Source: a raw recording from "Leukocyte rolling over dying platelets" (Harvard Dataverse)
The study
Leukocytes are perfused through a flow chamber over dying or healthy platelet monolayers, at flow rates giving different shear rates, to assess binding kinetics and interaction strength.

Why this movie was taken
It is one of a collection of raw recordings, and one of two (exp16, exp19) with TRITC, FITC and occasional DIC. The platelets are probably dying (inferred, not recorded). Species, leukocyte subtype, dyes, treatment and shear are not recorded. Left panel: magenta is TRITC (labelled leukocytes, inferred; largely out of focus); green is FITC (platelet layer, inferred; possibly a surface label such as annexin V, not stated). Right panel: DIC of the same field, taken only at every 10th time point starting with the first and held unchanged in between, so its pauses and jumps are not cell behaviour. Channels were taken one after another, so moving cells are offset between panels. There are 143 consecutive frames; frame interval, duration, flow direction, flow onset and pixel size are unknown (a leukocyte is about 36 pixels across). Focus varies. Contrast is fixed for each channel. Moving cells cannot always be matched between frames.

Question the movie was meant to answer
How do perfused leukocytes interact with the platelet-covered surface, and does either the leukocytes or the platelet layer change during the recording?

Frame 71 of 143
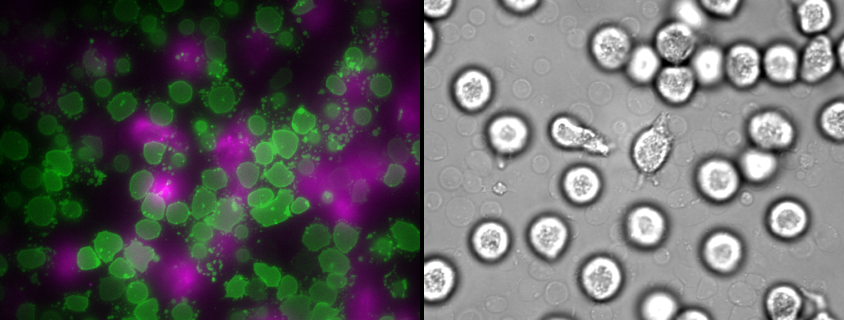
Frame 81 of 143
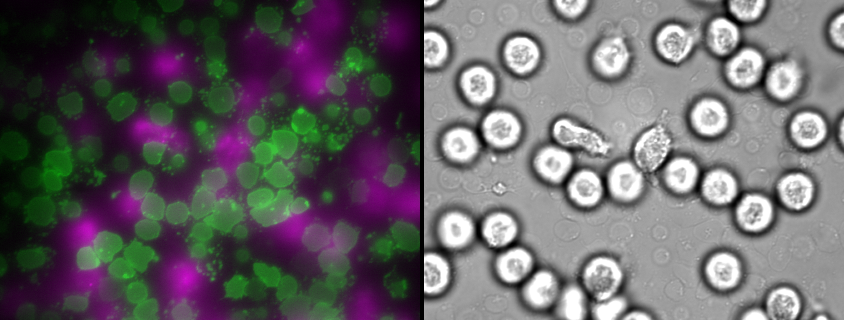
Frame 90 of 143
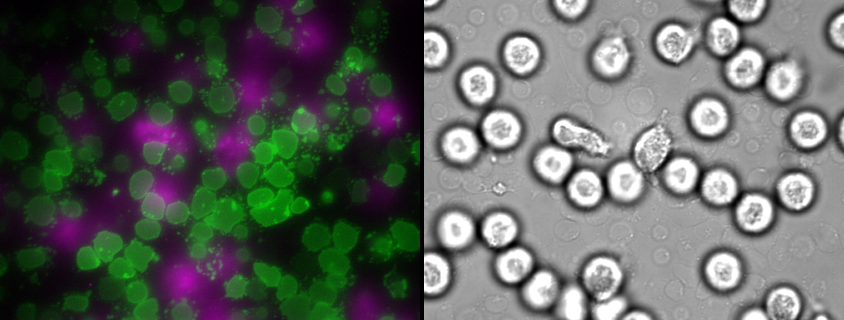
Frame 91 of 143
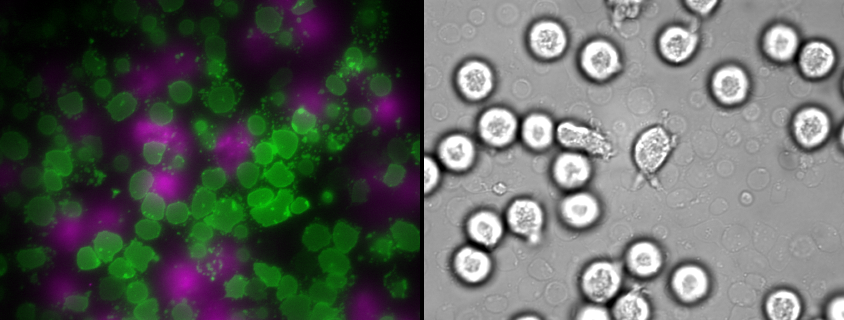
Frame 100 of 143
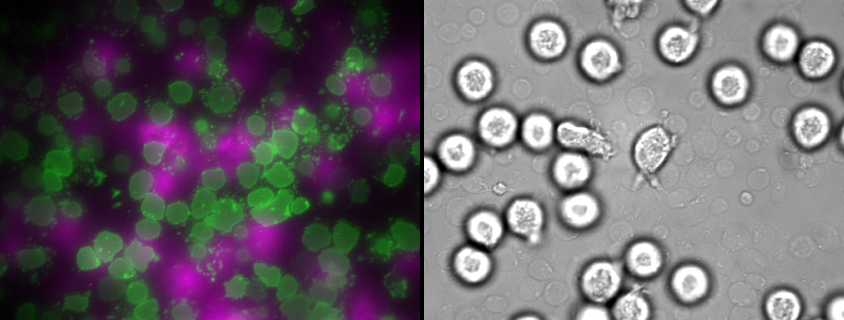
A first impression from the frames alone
A round cell may be arrested on a long-lived upstream tether that later becomes a visible stalk. A bright bead on a short strand lies upstream of a round cell at frame 71, and again just upstream at 81. By 121 a faint body occupies nearly the same place, and by 131-143 it is a brighter, column-like appendage. The round cell above it holds its site while edging slightly downstream by eye. This would fit one membrane tether, sling or trailing body bearing load for most of the recording without spreading. My notes treated the strand and the later hold as separate events. Identity of the cell between 71 and 81 is inferred.

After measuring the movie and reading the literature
Held white cell: early bead, later separate stalk
One white blood cell was very probably held in place for about half of the recording and had a small bead on its upstream side early and a thicker stalk there later, but the images do not show that bead and stalk are one long-lasting tether.

First, what could not be tested: DIC was taken every tenth frame, so bead and stalk cannot be followed into each other, and load cannot be measured. The single-tether claim needs both. It rests on one cell in one movie.

The hold is the firm part. A dim TRITC peak sits at the site in 71 of 73 frames from 71 to 143, when random sites have a median of 3 and a 99th percentile of 56. Its amplitude is steady (13.2 +/- 1.9), and the 12 passing peaks there before frame 70 were all brighter (17 or more). Frames 75-77 are swamped by bright neighbours and are the one window for replacement; place and amplitude match on both sides. In DIC the cell stays round and edges about 13 px downstream by 141, with drift of 0.2 px or less.

Both appendages lie upstream. The bead is clear in 2 of 8 DIC views and the stalk in 2. The bead is no fixed anchor: it moves with the cell from 71 to 81. It lies left of the cell axis, the stalk right. At 101 nothing is resolved; at 111 the site is hidden. Excess signal begins weakly at 121 and grows to 141. Part of the faint body at 121 is a platelet with a bright granule, there since frame 1 and seen beside the bead at 81. That platelet is unchanged in raw FITC under the stalk (ratio 0.81-0.82, correlation 0.95-0.97); an earlier, wrongly corrected ratio had suggested dips and is withdrawn.

Against this reading, the cell-to-appendage distances are alike (32-34 px), halo darkens the site at 91 and 101, and a thin tether would be invisible. I put two successive structures at about 65% and one persistent tether at about 15%. Whether the stalk is cell or attached material is untested.

Could the imaging have made this? DIC is a projection: a body above the surface can look attached, and overlap with the platelet adds signal at 121. Held DIC frames inflate the count, so 143 is not used. Sparse sampling could hide continuity or create an apparent gap. Halo and blurred TRITC limit what is seen. A drift or contrast artefact does not explain the stalk, since the bare site differs by only -0.9 to +2.1 at 1-41.

Of 3 other held round cells none shows this sequence. Rear tethers with bead-like swellings are known; the nearest paper opened is PMC4928115. What is left as new is the order of events on one cell. The record reports nothing of this kind.

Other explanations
1. One persistent load-bearing tether (about 15%). For: same cell, same upstream side, distances 32-34 px, downstream edging. Against: bead not fixed to the surface, side switch, nothing resolved at 101. Not excluded: an unseen thin tether with a sliding anchor.
2. The stalk is captured, unlabelled third-party material (about 15%). No test here separates it from a cell extension; TRITC is too blurred. The sub-case of a lifted platelet is disfavoured: in raw FITC its ratio to a neighbour is 0.81-0.82 from 71 to 143 (0.76-0.84 before), and the patch correlates 0.95-0.97 with frame 51 throughout.
3. The cell was replaced at 75-77 (about 5%). Against: same place and amplitude on both sides.
4. The bead is a fixed surface particle: rejected. The spiky particle at (500,188) is another object, and the bead's sites are bare at 1-41.
5. Imaging artefact: see the full report.

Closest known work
Nearest opened: PMC4928115 (passages). Mouse neutrophils rolling on P-selectin form rear tethers 1.2-30 um long; breaking gives a forward microjump; some have grape-like structures. Same: thin rear appendages with bead-like swellings. Differs: purified P-selectin, high shear, rolling and not a long hold. Left as new: only the order bead, then thicker stalk, on one held cell over probably dying platelets.
PMC8230032 (passages): review; tethers bear load, can break at the anchor or along their length, and were seen by DIC with platelets, citing Schmidtke and Diamond 2000 (J Cell Biol). That paper, by its title the closest match, was not returned by a title search and was not opened, so novelty on platelets is unchecked.
PMC3656870 (abstract opening only, not opened): monocyte arrest on elongated alpha4beta1/VCAM-1 tethers. Differs: THP-1 cells, AFM, VCAM-1.

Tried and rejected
Withdrawn: my first FITC ratios (0.48-0.71) subtracted red from green; frames 71-100 then fell to 0.48-0.57, which I had left out. Green does not depend on red (slope 0.003), so the subtraction was wrong, and raw green shows no dip. Fixed-particle explanation of the bead: rejected. Lifted platelet: disfavoured. TRITC in the stalk: not separable from the cell's glow. The DIC mask breaks at frame 121, so no centre is given there and automatic linking stops at 111. Tracing the cell before frame 70: a dim blob drifts up from the spiky particle at 60-70, identity not secure. exp16: unavailable.

